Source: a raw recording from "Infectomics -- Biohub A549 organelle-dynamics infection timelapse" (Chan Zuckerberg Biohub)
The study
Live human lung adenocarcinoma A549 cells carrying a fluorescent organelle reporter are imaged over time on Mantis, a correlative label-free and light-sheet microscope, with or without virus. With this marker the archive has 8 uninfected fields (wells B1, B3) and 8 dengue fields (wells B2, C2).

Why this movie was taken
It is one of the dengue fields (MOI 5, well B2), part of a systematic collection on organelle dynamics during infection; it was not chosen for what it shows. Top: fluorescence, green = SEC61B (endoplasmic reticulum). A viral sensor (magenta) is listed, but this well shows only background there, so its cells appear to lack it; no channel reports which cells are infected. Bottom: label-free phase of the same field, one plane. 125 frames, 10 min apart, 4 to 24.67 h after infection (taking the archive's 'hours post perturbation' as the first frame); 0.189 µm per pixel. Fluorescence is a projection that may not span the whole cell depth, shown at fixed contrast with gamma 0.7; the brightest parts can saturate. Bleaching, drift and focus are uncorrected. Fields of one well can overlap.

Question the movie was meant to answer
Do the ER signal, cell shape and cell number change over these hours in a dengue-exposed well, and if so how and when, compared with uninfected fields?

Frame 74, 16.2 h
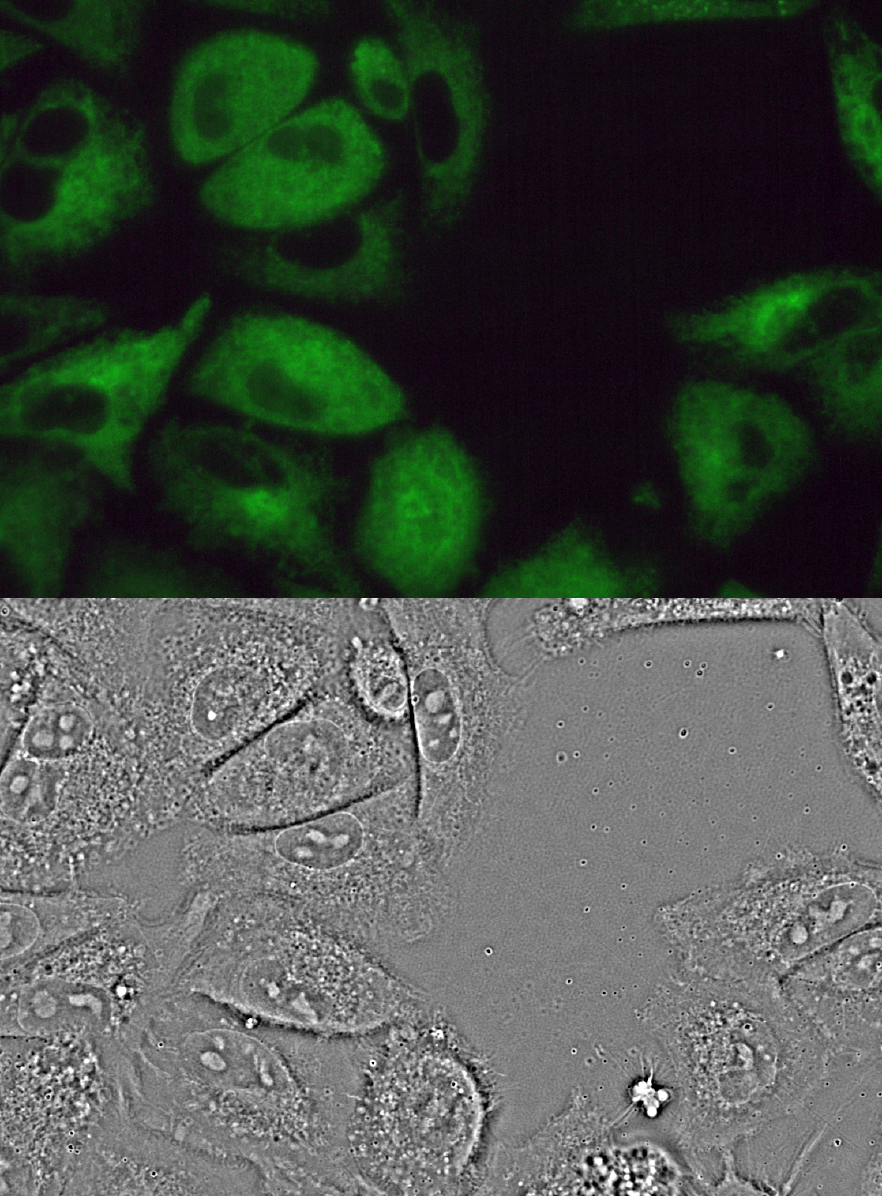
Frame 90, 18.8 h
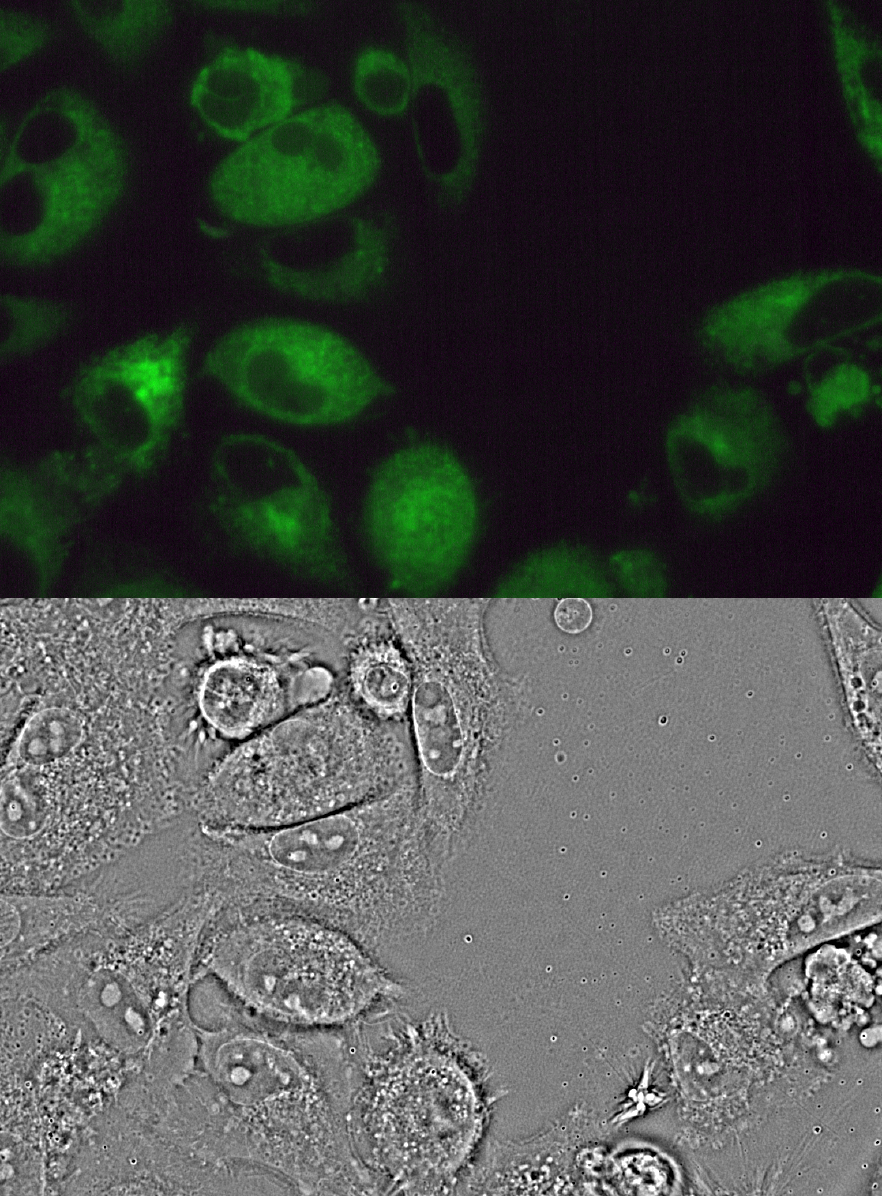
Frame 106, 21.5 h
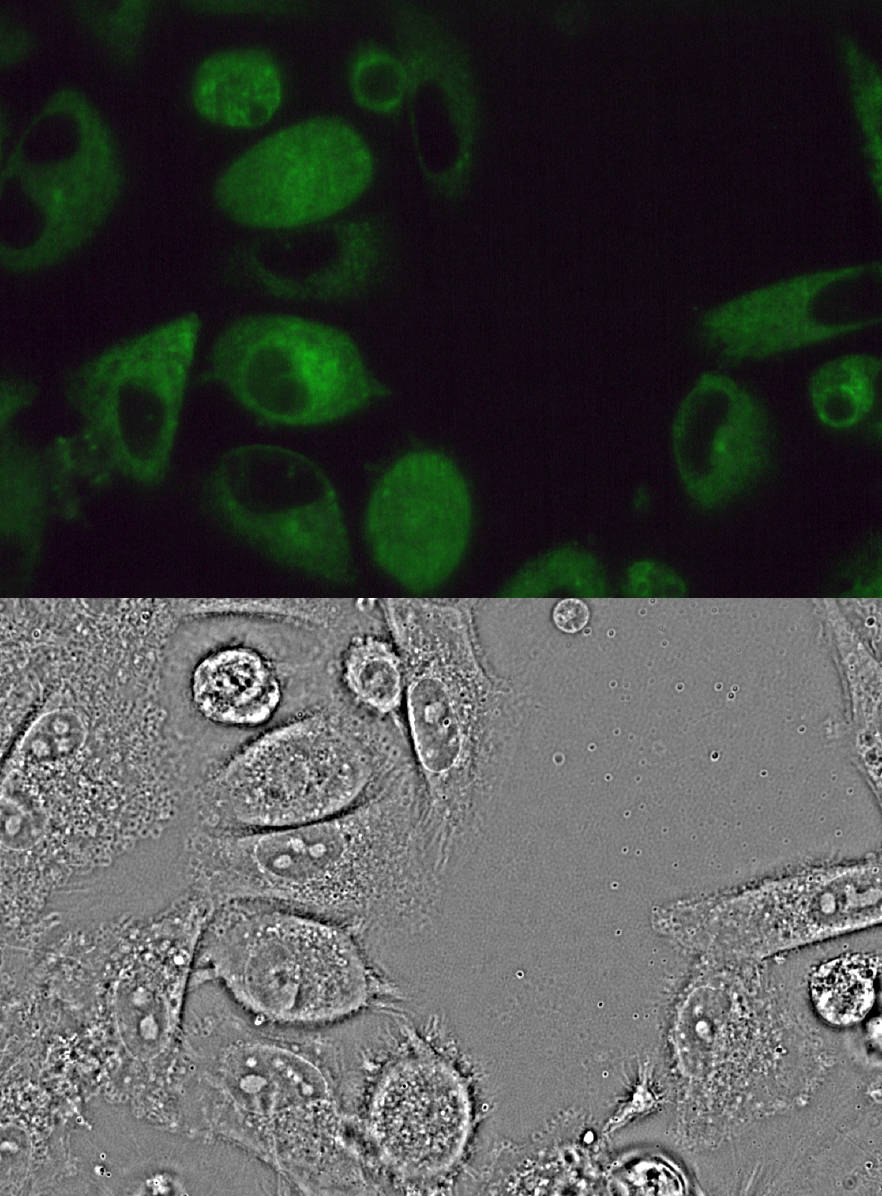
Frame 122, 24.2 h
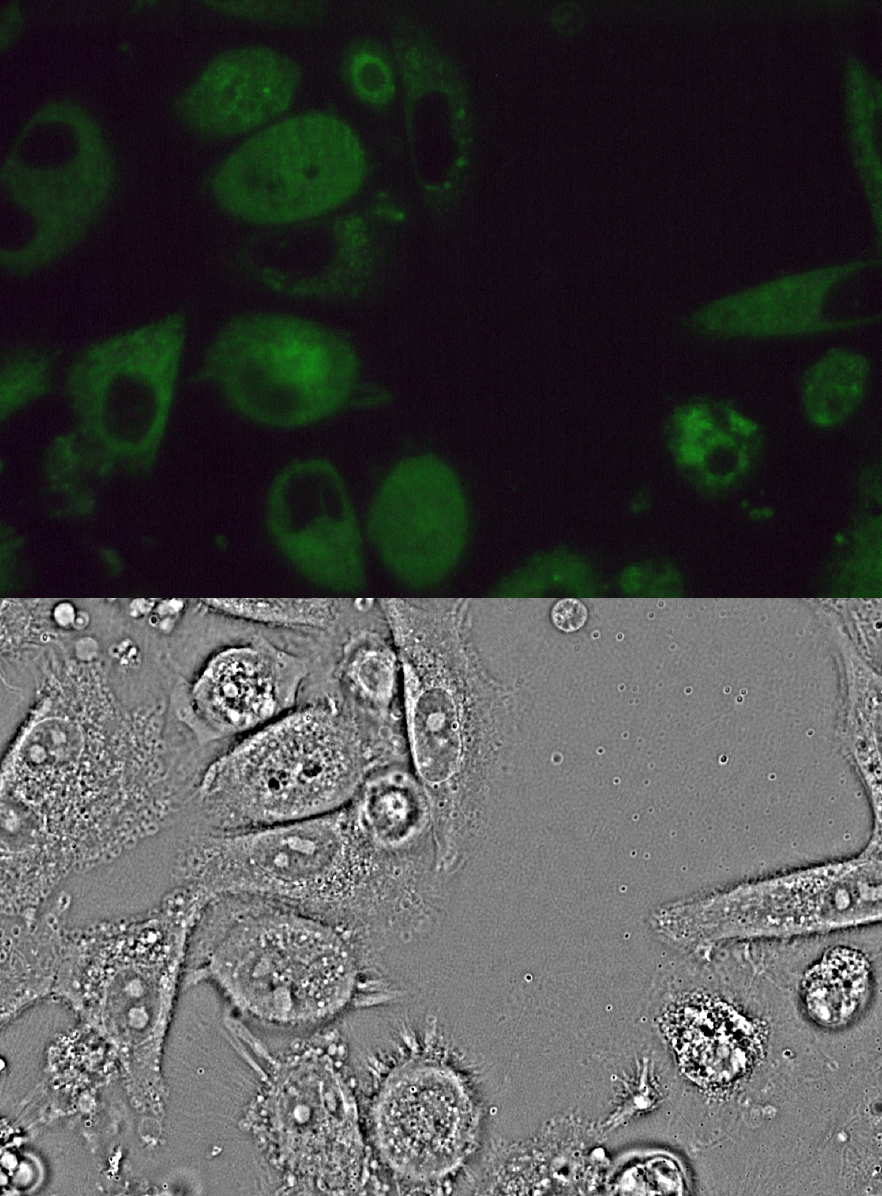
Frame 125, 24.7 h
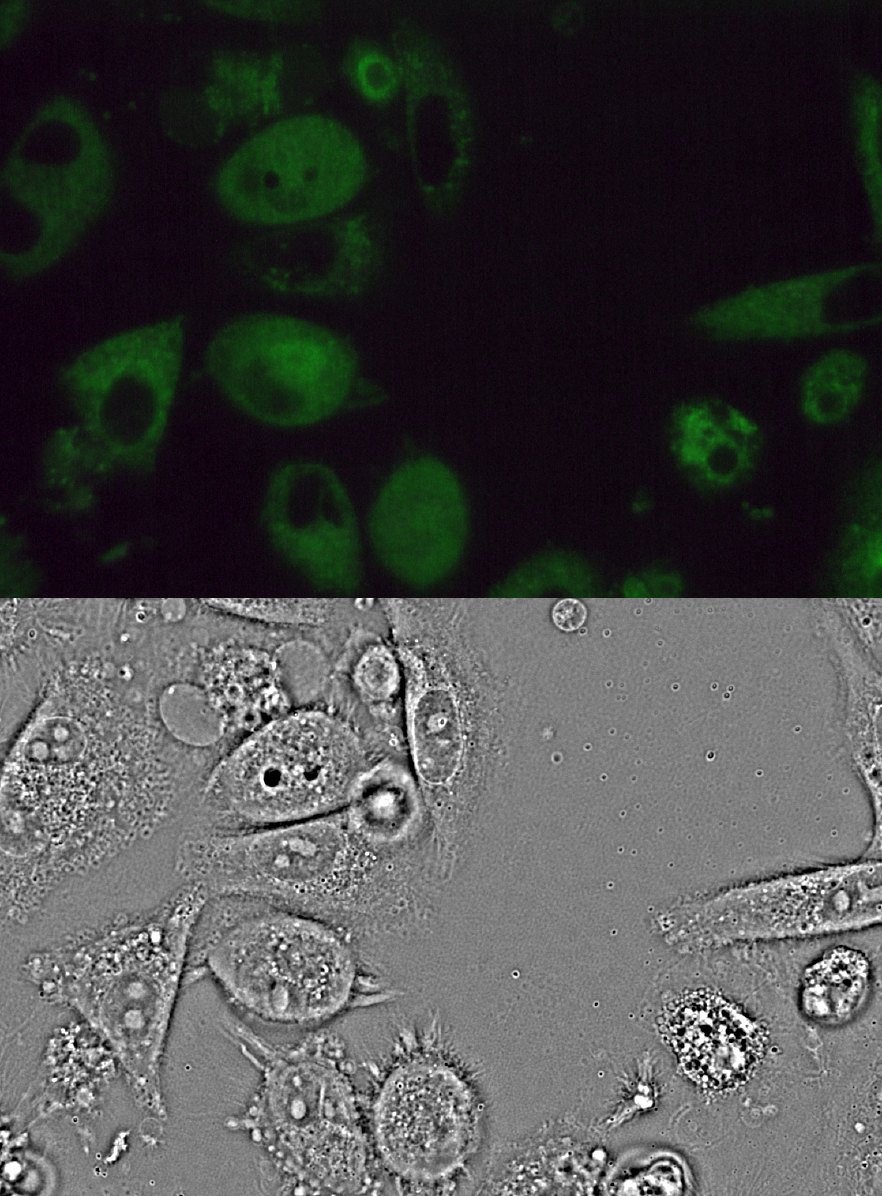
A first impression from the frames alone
Bright SEC61B puncta appear late in two dim cells. Seen: the narrow cell's SEC61B rim carries separate bright spots from about 21.5 to 22.2 h, clearest at 22.8 to 24.7 h. The cell below the pair also becomes increasingly punctate beside its nucleus by 23.3 to 24.7 h. Earlier, both had a finer, more even network. The first spots precede the lodging of the drifting dead body by 22.3 h. Known: dengue rearranges ER into vesicle packets and convoluted membranes. Inference: the puncta could be ER whorls, ER-phagy, viral membranes, fragmentation or lysosomal autofluorescence exposed by bleaching. The notes do not describe this change.

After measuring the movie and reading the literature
Late bright ER spots, not specific to dengue
Small bright spots do appear late in two dim cells of the dengue movie, but spots of the same look occur in all three uninfected fields checked, and what they are is untested.

What cannot be tested comes first. No channel marks infected cells, no lysosome, autophagy or viral RNA stain exists, and the images are projections of an unknown part of the cell depth. Cause and identity of the spots are therefore untested.

The observation holds in 2 of 2 named cells, one clearly. In the narrow cell, spots beside the nucleus appear at frames 106-108 and are seen in later sharp frames. The five brightest spots rise from 34 (frames 96-105) to 55-65 while the diffuse ER signal falls from 50 to 33. The lower cell changes less (36 to about 50) and was partly granular earlier. Spot number does not jump, and the ER mesh gave equally strong peaks in early frames. The first spots precede the drifting dead body.

The dengue reading is not supported. By eye, dim cells with spots occur in 3 of 3 uninfected fields, one weakly. A binucleate uninfected cell has brighter spots than the dengue cell, but from frame 40-60 onward. Of three uninfected cells measured, one, a spindle cell, repeats the late onset (25 to 58), noisily; a long cell does not. So the reader's refuting condition is met for the presence of spots and, in one cell, for the hours. Two field-wide counts do not help: both miss the case visible in the main movie. In one of them dengue field C_2_001000 scores highest (7/54 tiles against 3/42, 0/7 and 0/26 uninfected), which goes against my reading, though that field is full of dead-cell debris.

Could the imaging make it? In part. Spots vanish in blurred frames 102, 104, 119 and 123, and spot brightness in the dengue-well cells varies together with that in an uninfected cell of another well (r 0.75-0.81), so the microscope's focus sets part of how bright they look. At similar field sharpness the narrow-cell spots still rise. Gamma was removed. A shift of granules into the projected slab cannot be excluded. Bleaching or reporter loss lowers the diffuse signal about threefold and raises contrast, but cannot make spots brighter.

Granules in a very dim cell from frame 1 suggest lysosome-like bodies; ER-phagy, ER clustering and autofluorescence stay open. Phase texture does not decide.

The nearest paper opened, PMC10754076, shows flavivirus ER clusters from about 16 h that grow and merge near the nucleus. Here they stay small and occur without virus. The record has no paper and does not mention spots.

Verdict: a real, minor change in low-expressing cells, not specific to dengue in the three dengue and three uninfected fields seen. All uninfected fields are one well, so a small effect of virus on timing is not excluded.

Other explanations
1. Focus or slab change (contributor about 35%; sole cause about 12%). For: after removing trends, spot amplitude in the two dengue-well cells moves together with the uninfected binucleate cell in another well (r 0.75 and 0.81; spindle only 0.29 and 0.42). Much of this is the shared blurred frames 102, 104, 119, 123. Against: at similar field sharpness (7.5 at 96-105, 8.1 at 113-125) narrow-cell spots still rise from about 34 to 61.
2. ER-phagy or stress-induced ER clustering, as identity of the spots (about 40%). For: absolute rise, perinuclear place, also uninfected. Against: no marker.
3. Autofluorescent lysosomes unmasked by bleaching, as identity (about 30%). For: granules in a very dim cell from frame 1. Against: absolute rise.
4. Dengue vesicle packets or convoluted membranes (about 7%). For: compatible hours. Against: spots in uninfected cells; no growth and merging seen. Dengue field C_2_001000 does have the highest late count of strongly punctate tiles (7/54; uninfected 3/42, 0/7, 0/26), but it is rich in dead-cell debris, is a different reporter line, and the other two dengue fields are 0/10 and 0/41.
5. Early dying or ER fragmentation (about 10%). For: many neighbours die and dead cells are punctate. Against: both cells stay attached in phase to frame 124.
Identity and cause percentages overlap and need not sum to 100.

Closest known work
Nearest opened: PMC10754076 (passages): live SIM with an ER reporter; flavivirus ER clusters from about 16 hpi grow and merge into perinuclear replication compartments, also stated for DENV. Same: ER marker, hours, perinuclear place. Differs: clusters merge and are tied to virus; here spots stay small and occur in uninfected cells.
PMC9640912 (opened, passages): DENV protease ER reporter in U2OS; reporter moves to the nucleus from about 8 hpi and ER signal rises. Differs: no such puncta in the passages read; here ER signal falls.
PMC7459426 (opened, passages): ER-phagy via TFEB/TFE3-FAM134B, RAMP4 reporter. Same only in general mechanism.
Not opened, abstracts only: PMC11864615, PMC10136497, PMC9126229 (reporters of delivery to lysosomes; ER-phagy review), PMC8486381 (ER cargo puncta sent to lysosomes).
Left as new: nothing established, only another instance of granular ER-reporter signal in long live imaging.

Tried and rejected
Field spot density in dim cytoplasm: late 86, 68, 101 per 1000 um2 in dengue and 97, 49, 97 in uninfected. It does not rise in the main field (104 to 86) where spots are seen, so it is not evidence of absence.
Tile test: strongly punctate tiles at frames 113-125, dengue 0/10, 0/41, 7/54; uninfected 3/42, 0/7, 0/26. It finds 0/10 in the main movie, so it misses the visible case and its zeros do not count; the 7/54 is noted as going against my reading.
Phase identity: fluorescence and phase texture correlate (mostly 0.2-0.4 in the dengue-well cells), equally before the spots, so not diagnostic.
One early script returned nothing and was replaced by checks. Movies not opened were used for one mean grey level only, not as evidence.
A closer look at dengue field B_2_000001 shows a single bright spot moving in a dim cell and faint grains, also around frames 100-121.

